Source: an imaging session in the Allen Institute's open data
# Faint gratings recruit the interneurons of upper visual cortex, and fast ones turn them down

A stronger stimulus might be expected to call up more inhibition. In the upper third of this mouse's primary visual cortex, most inhibitory neurons did the opposite. While the animal sat still, faint stripes drifting across a screen excited 80% of 633 interneurons. Bold, fast stripes pushed 89% of them below their level on a blank screen.

Two small groups stood apart. Thirty-six mostly deep cells were driven by the fast stripes that quietened the rest. Twenty-three mostly shallow cells came on slowly when the mouse settled into a long rest. During runs of bold gratings the two groups took turns, even while the animal was not moving.

## The circuit and the experiment

Cortical interneurons release GABA and come in several families. Parvalbumin (PV) cells inhibit the cell bodies of excitatory neurons, and somatostatin (SST) cells inhibit their dendrites. VIP cells mainly inhibit SST cells. Neurogliaform cells, common in layer 1, spread a slow inhibition around themselves. Because these families also inhibit each other, their combined response to a stimulus is hard to predict from any one of them.

Here the calcium indicator jGCaMP8s was expressed in inhibitory neurons of all families in a four-month-old female mouse. A two-photon microscope followed a column of cortex 400 µm wide at eight depths, from 42 µm in layer 1 to 320 µm near the top of layer 4, about 9.5 times a second for 63 minutes. The families could not be told apart, so every cell identity offered below is a guess.

The mouse had no task and was free to run on a disc. It saw 1,094 gratings moving in eight directions, each for two seconds followed by one second of grey. In one kind of block, contrast varied from 5% to 80% at a drift rate of one cycle per second (1 Hz). In the other, drift rate varied from 1 to 15 Hz at 80% contrast. Each block ran twice, with six minutes of grey in the middle of the session. The logged stimulus times ran 20 seconds ahead of the cells' responses in all four blocks and were shifted to match. The conditions were logged only by number and are taken to be in ascending order. The responses support this, but cannot confirm the absolute directions or the order of the three fastest rates.

A response below is the change from the grey just before a grating, as a percentage of the cell's average fluorescence. "Excited" and "suppressed" mean statistically reliable across trials. The mouse was still for just over half of the gratings and running for a quarter.

## Most interneurons prefer the faintest gratings

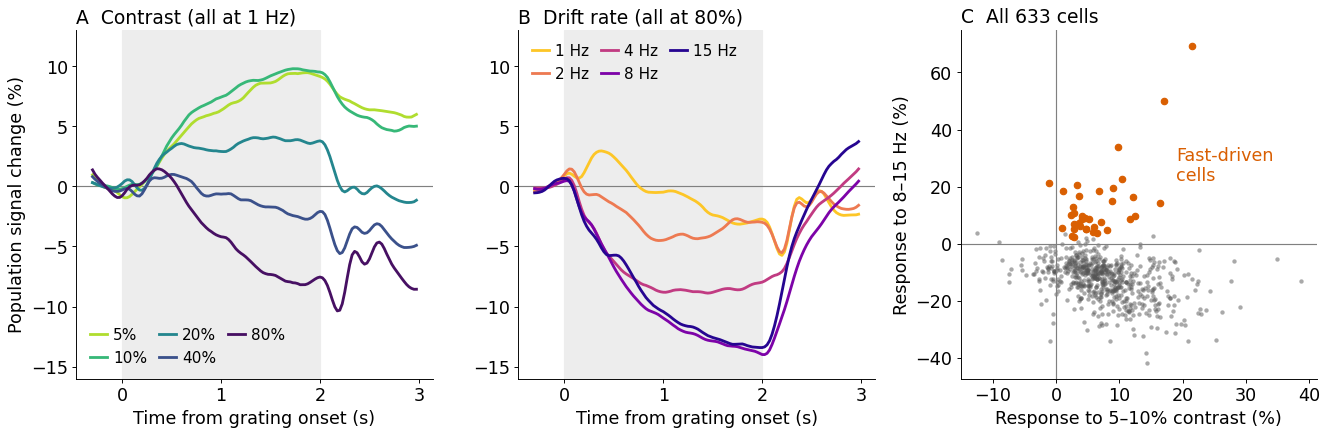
Panel A shows the average of all cells in the still mouse, with the grating period shaded. Gratings of 5% and 10% contrast raised the signal by 7% and 8%, whereas it fell by 2% on the few trials with no grating. The response shrank to 3.5% at 20% contrast, vanished at 40%, and became a fall of 5% at 80%. In all, 79% of cells responded more to 5–10% contrast than to 80%, and only 7% did the reverse. The preference for faint gratings held in 75–86% of cells at every depth down to 276 µm, and weakened to about half at 320 µm. The surrounding fibres brightened too, and with their glow subtracted in full, faint gratings excited 60% of cells rather than 80%.

The faint gratings did more than alert the animal. Running speed did not depend on contrast, and the cells carried details of the stimulus. At 5% contrast, their joint activity identified which of the eight directions was shown on 62% of held-out trials, where chance is 12.5%.

Other work shows that VIP cells respond at low contrast and are suppressed at high contrast, while SST cells do the reverse (Millman and colleagues, eLife, 2020). Layer 1 neurogliaform cells also favour low contrast (Huang and colleagues, 2024 preprint). The surprise here is the extent, since so large a majority across these depths is probably too many to be those two types alone. The population also responded to all eight directions, whereas VIP cells are reported to strongly favour front-to-back motion. Millman and colleagues found that layer 2/3 excitatory cells, as a population, prefer low contrast too. Many of these interneurons may therefore simply follow their excitatory neighbours.

## Fast gratings suppress nine cells in ten

At high contrast, faster drift deepened the suppression (panel B). The population fell by 1% at 1 Hz, 4% at 2 Hz, 8% at 4 Hz, and 11–12% at 8 and 15 Hz. The 1 Hz fall is smaller than in panel A because the cells started lower in these blocks, not having recovered from the previous grating. The two fastest rates suppressed 565 of the 633 cells, including 99% of those at 42 µm. The population signal fell on 135 of 136 such trials in the still mouse, and it fell for all eight directions. The same neurons made both responses: 461 were excited by faint gratings and suppressed by fast ones (lower right of panel C).

A general dimming could be an artefact, for example from widening blood vessels, but the timing argues for a neural cause. The fall was under way within 0.2 seconds and was half undone 0.3 seconds after the grating ended. It appeared in 96% of cells with no correction for the glow of surrounding fibres, and in 82% with that glow subtracted in full. The cortex was still seeing the stimulus, because direction could be read out on 42% of 15 Hz trials.

Discrete calcium events also fell, by about 40% in total, though reliably in only about a third of cells. Much of the suppression may be a loss of steady background firing, which such sparse events capture poorly.

The probable mechanism is a withdrawal of excitation. Cortex behaves as an inhibition-stabilised network, in which extra drive to inhibitory cells can lower both excitatory and inhibitory firing (Sanzeni and colleagues, eLife, 2020). A bold, fast grating might engage a few strong inhibitors that damp the local excitatory cells, leaving the other interneurons without their usual input. Excitatory cells were not recorded, so this is a hypothesis. It also goes against a report that grating-responsive PV and SST cells are almost all excited (Bugeon and colleagues, Nature, 2022). That study used half-second gratings at 2 Hz, which might account for the difference.

## A deep minority is driven by speed

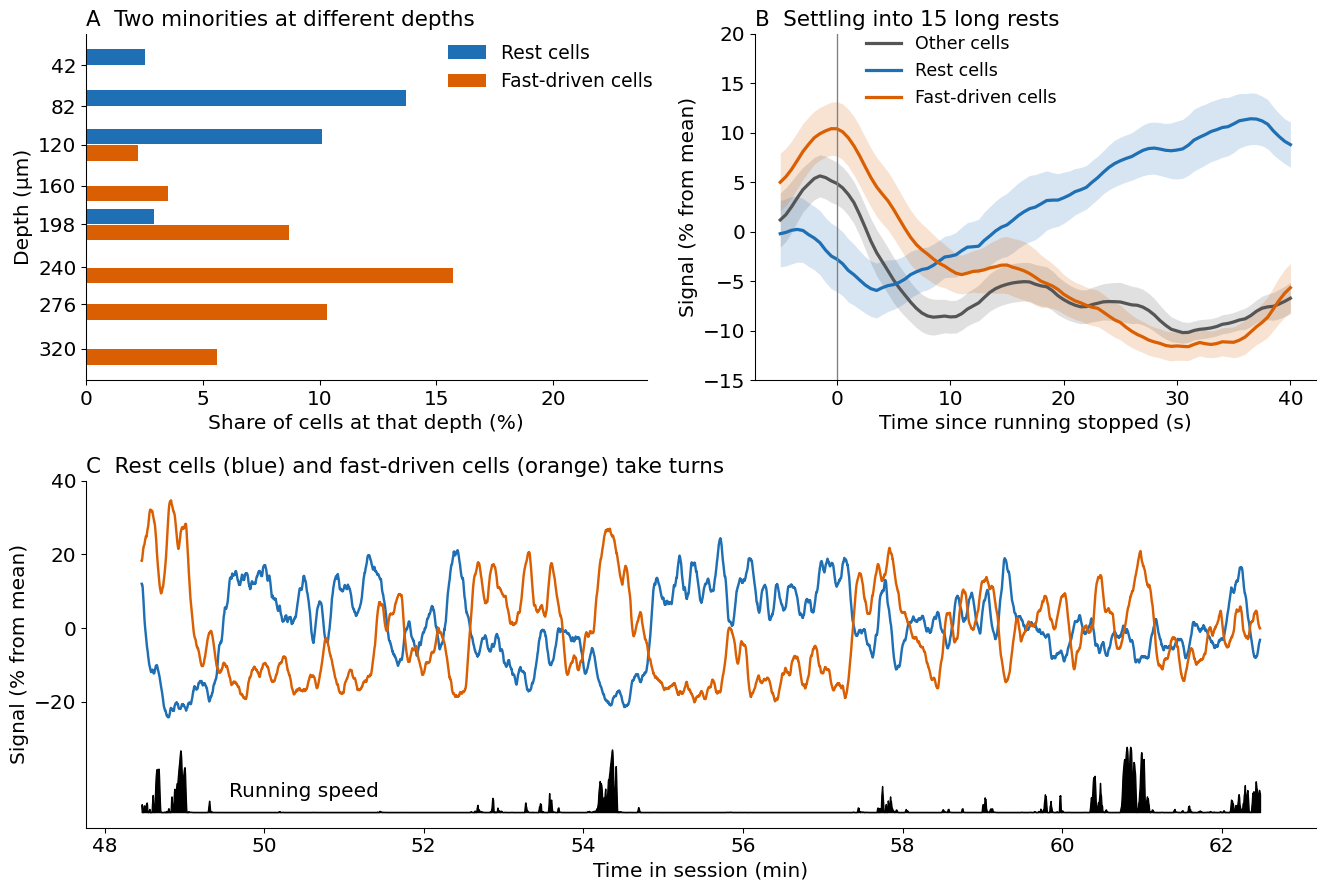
Thirty-six cells, 6% of the population, were excited by the fast gratings. Their response grew steadily with drift rate, from 4% at 1 Hz to 16% at 15 Hz, and reached 28% at 15 Hz during running. None lay in the two shallowest planes. Thirty-one lay at 198 µm or deeper, and at 240 µm they made up 16% of the cells (panel A, orange).

Of the 28 cells that qualified in the first drift-rate block alone, 24 qualified again half an hour later. The group's exact size is less certain than its existence. Its members sit among fibres that are dimming, and only nine rose reliably before that background was removed.

In the still mouse the group responded about equally to all contrasts, by 6–9%, and most members were excited by faint gratings. Only during running did it favour high contrast, rising from 6% at the faintest to 20% at the boldest. That preference and their depth would fit SST cells, which inhibit the other interneuron families, although the response to faint gratings would not. They are candidates for the source of the suppression, but a simple test did not support this. On trials when they responded more, the other cells were less suppressed rather than more (correlation +0.30). Shared arousal could hide an inhibitory link, or the suppression could come from deeper cells or from the thalamus.

## A shallow minority marks long rests

Running raised the activity of 571 cells, or 90%, as is usual for interneurons in visual cortex. The median change across the population was 20%, but only 5% during the six minutes of grey. Twenty-three cells went the other way (16 to 34, depending on the criterion), most of them modestly and a few by 20–29%. Nineteen of these "rest cells" lay at 82 or 120 µm, around the border of layers 1 and 2, and none lay below 198 µm (panel A, blue).

They were slow to register that running had stopped (panel B). Most interneurons fell to their resting level within about ten seconds. The rest cells stayed low at first and then climbed for about half a minute, gaining 14%. They rose in 14 of the 15 rests that lasted over 40 seconds. A mechanical jolt of the brain with each step would not produce so long a delay. Their visual responses were ordinary, and 22 of the 23 were suppressed by fast gratings.

In the drift-rate blocks, the rest cells and the fast-driven cells alternated (panel C shows the second). Counting only time when the mouse was still, their slow fluctuations had correlations of −0.65 and −0.66 in these two blocks, and their opposite responses to the gratings did not explain this. Random groups of cells from the same depths instead rose and fell together (+0.68), as did the fibres surrounding the two groups. The bulk of the running-activated cells showed little opposition to the rest cells (−0.19 and −0.03). The alternation was not constant, however. It was weak in both contrast blocks, at about −0.3, and absent during the mouse's brief pauses on the grey screen.

Stillness is therefore not one inhibitory state: the balance can slide between the deep group and the shallow one. The likely driver is arousal, which fades gradually after movement along with acetylcholine and noradrenaline. No pupil measurement was available to confirm this. Bugeon and colleagues found a neurogliaform subtype, and a putative layer 1 VIP type, that are most active in quiet, synchronised states. Either could be the rest cells. Direct inhibition of the shallow group by the deep one is another possibility that this recording cannot exclude.

## Running can reverse a response

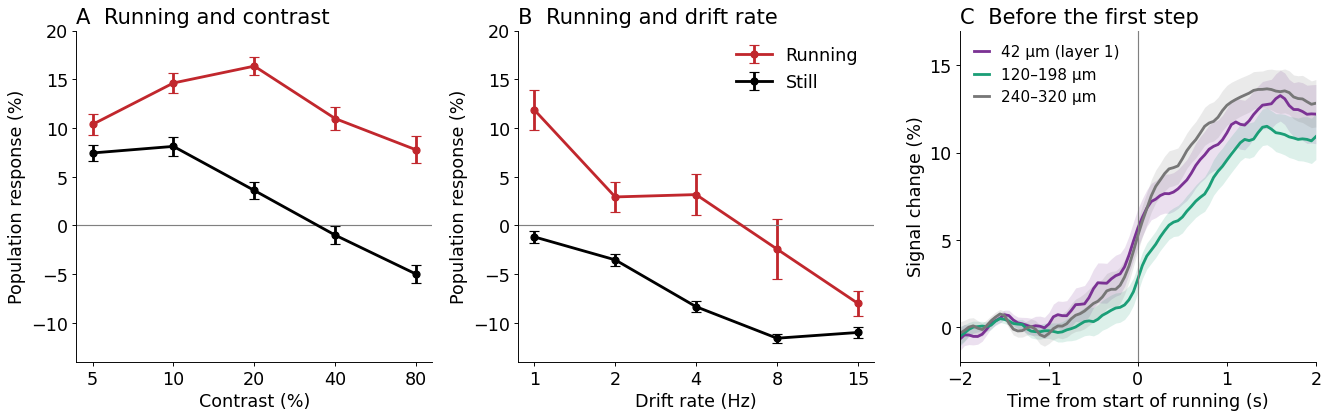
Running changed what the cells did with the same stimulus. An 80% grating at 1 Hz suppressed 60% of cells in the still mouse and excited 16%. During running it excited 58% and suppressed 10%. In 158 cells, a quarter of the population, the response reliably changed sign.

Running also moved the most effective contrast from 5–10% up to 10–20%, where the response reached 15–16% (panel A, with standard errors). It added only about 3 percentage points at the faintest contrast but about 13 at contrasts of 20% and above. The mouse ran most in the first block, but running also raised responses at every contrast in the later one. Cells that preferred high contrast grew from 7% to 16% of the population, and to 35% at the deepest level.

This rescue had a limit (panel B). Running removed the suppression at 2 and 4 Hz, but at 15 Hz the population fell by 8% over 23 running trials, against 11% in stillness. Fast gratings suppressed it about equally a few seconds after a run and well over a minute after one, so the suppression is not a product of drowsiness.

Locomotion is known to affect interneurons differently depending on the stimulus (Dipoppa and colleagues, Neuron, 2018). One reading of this session is that every grating brings both excitation and suppression, with suppression growing with contrast and speed. Running would strengthen the excitation enough to win for slow gratings but not for the fastest.

## Shallow and deep cells stir before the first step

Activity began to rise before the mouse moved (panel C). Across 62 starts from stillness, cells at 42 µm had already risen by about 3% between 0.5 and 0.1 seconds before the disc turned. Cells at 240–320 µm had risen by about 2%, which was not reliably less. Cells at 120–198 µm lagged, at about 1%, and layer 1 was ahead of them on 39 of the 62 starts. Within two seconds of the start, all three depth ranges had gained about 11–13%.

Layer 1 receives dense input from other cortical areas and from neuromodulatory centres, so its interneurons are well placed to hear early of a coming movement. But the deep cells rose too, as did the fibres around both groups, which suggests a widespread arousal signal rather than one private to layer 1. Whisking or a change of posture before the first step would have gone undetected, so the lead need not reflect a motor plan.

## Gratings leave traces for seconds, but not for the hour

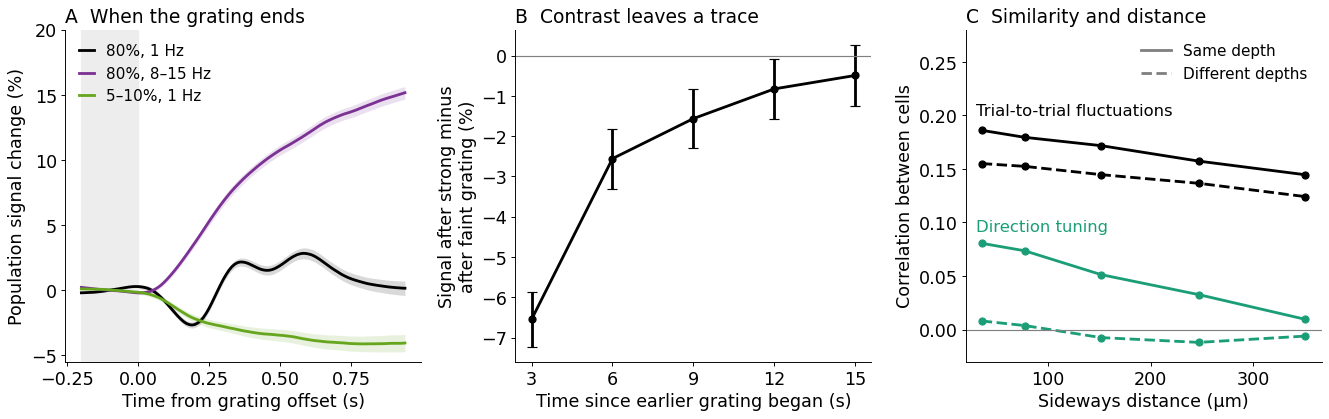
How the population recovered depended on what it had just seen (panel A). After a fast grating it climbed back smoothly. After a slow, high-contrast grating it first dipped, reaching a trough 0.19 seconds after the screen went grey, and then rebounded twice, at 0.36 and 0.58 seconds. The dip appeared on 96% of 108 still trials, at every depth, and at least as strongly in the surrounding fibres. During running the signal simply fell, with no rebound, and by the last block the two bounces had largely merged.

This spacing corresponds to roughly 4 Hz, close to the fastest rhythm the microscope could follow. Visual stimuli are known to evoke 3–5 Hz voltage oscillations in mouse visual cortex (Einstein and colleagues, Journal of Neuroscience, 2017), and that rhythm has been linked to the loop between thalamus and cortex. The interneurons may be riding a short burst of it. If so, the absence of ringing after fast gratings suggests that they leave the loop in a different state.

Contrast left a longer trace (panel B). During the next grating, the signal was 6.5 points lower if the previous one had been strong rather than faint. The difference was 2.6 points two gratings later and barely detectable three gratings later, about nine seconds on. The contrast of the upcoming grating had no such effect, as expected. The cells were carrying over a level of calcium and had not become less responsive, since their rise from that lower level was actually larger. Discrete events showed no reliable carry-over, so slow clearance of calcium could matter as much as persistent firing.

Over the hour the average responses did not wear off. Faint gratings gave +7.2% in the first block and +7.9% when it was repeated 34 minutes later. Fast gratings gave −10.9% and then −11.6%.

## Fluctuations are shared widely, while tuning is largely individual

With the effects of stimulus and running set aside, cells still fluctuated together from trial to trial, and distance mattered little (panel C). Pairs at the same depth had a correlation of 0.19 when within 50 µm of each other and about 0.15 when over 300 µm apart. Cells stacked more than 200 µm above one another also shared 0.15. Subtracting the background glow in full lowered these values by about a third but kept the gentle slope.

Direction preference was more individual. At 40–80% contrast, 61% of cells distinguished between directions. They shared one bias, with the gratings taken to be horizontal and vertical giving population responses 6 points higher than oblique ones. A typical cell kept its tuning between the two halves of the session, with a correlation of 0.67, or about 0.5 without the shared bias. Without that bias, close neighbours resembled each other only slightly (0.08), and distant cells not at all (0.01). The small local similarity vanished between depths and could be shared background light. The pattern would arise if each interneuron sampled its own mixture of nearby excitatory cells while all received a common signal about brain state.

## What this session adds

In this one mouse, the activity of most upper-layer interneurons did not scale with the strength of the visual input. It was highest for faint, slow patterns and during running, and lowest for bold, fast ones. Depth mattered most for the exceptions, with rest cells near the top and fast-driven cells lower down.

Calcium in cell bodies is not the same as inhibition delivered. The signal may under-report fast-spiking PV cells, and a few strongly driven cells could outweigh many quiet ones. The most useful next measurement would be the molecular identity of the two minorities, together with the response of excitatory cells to the same fast gratings.

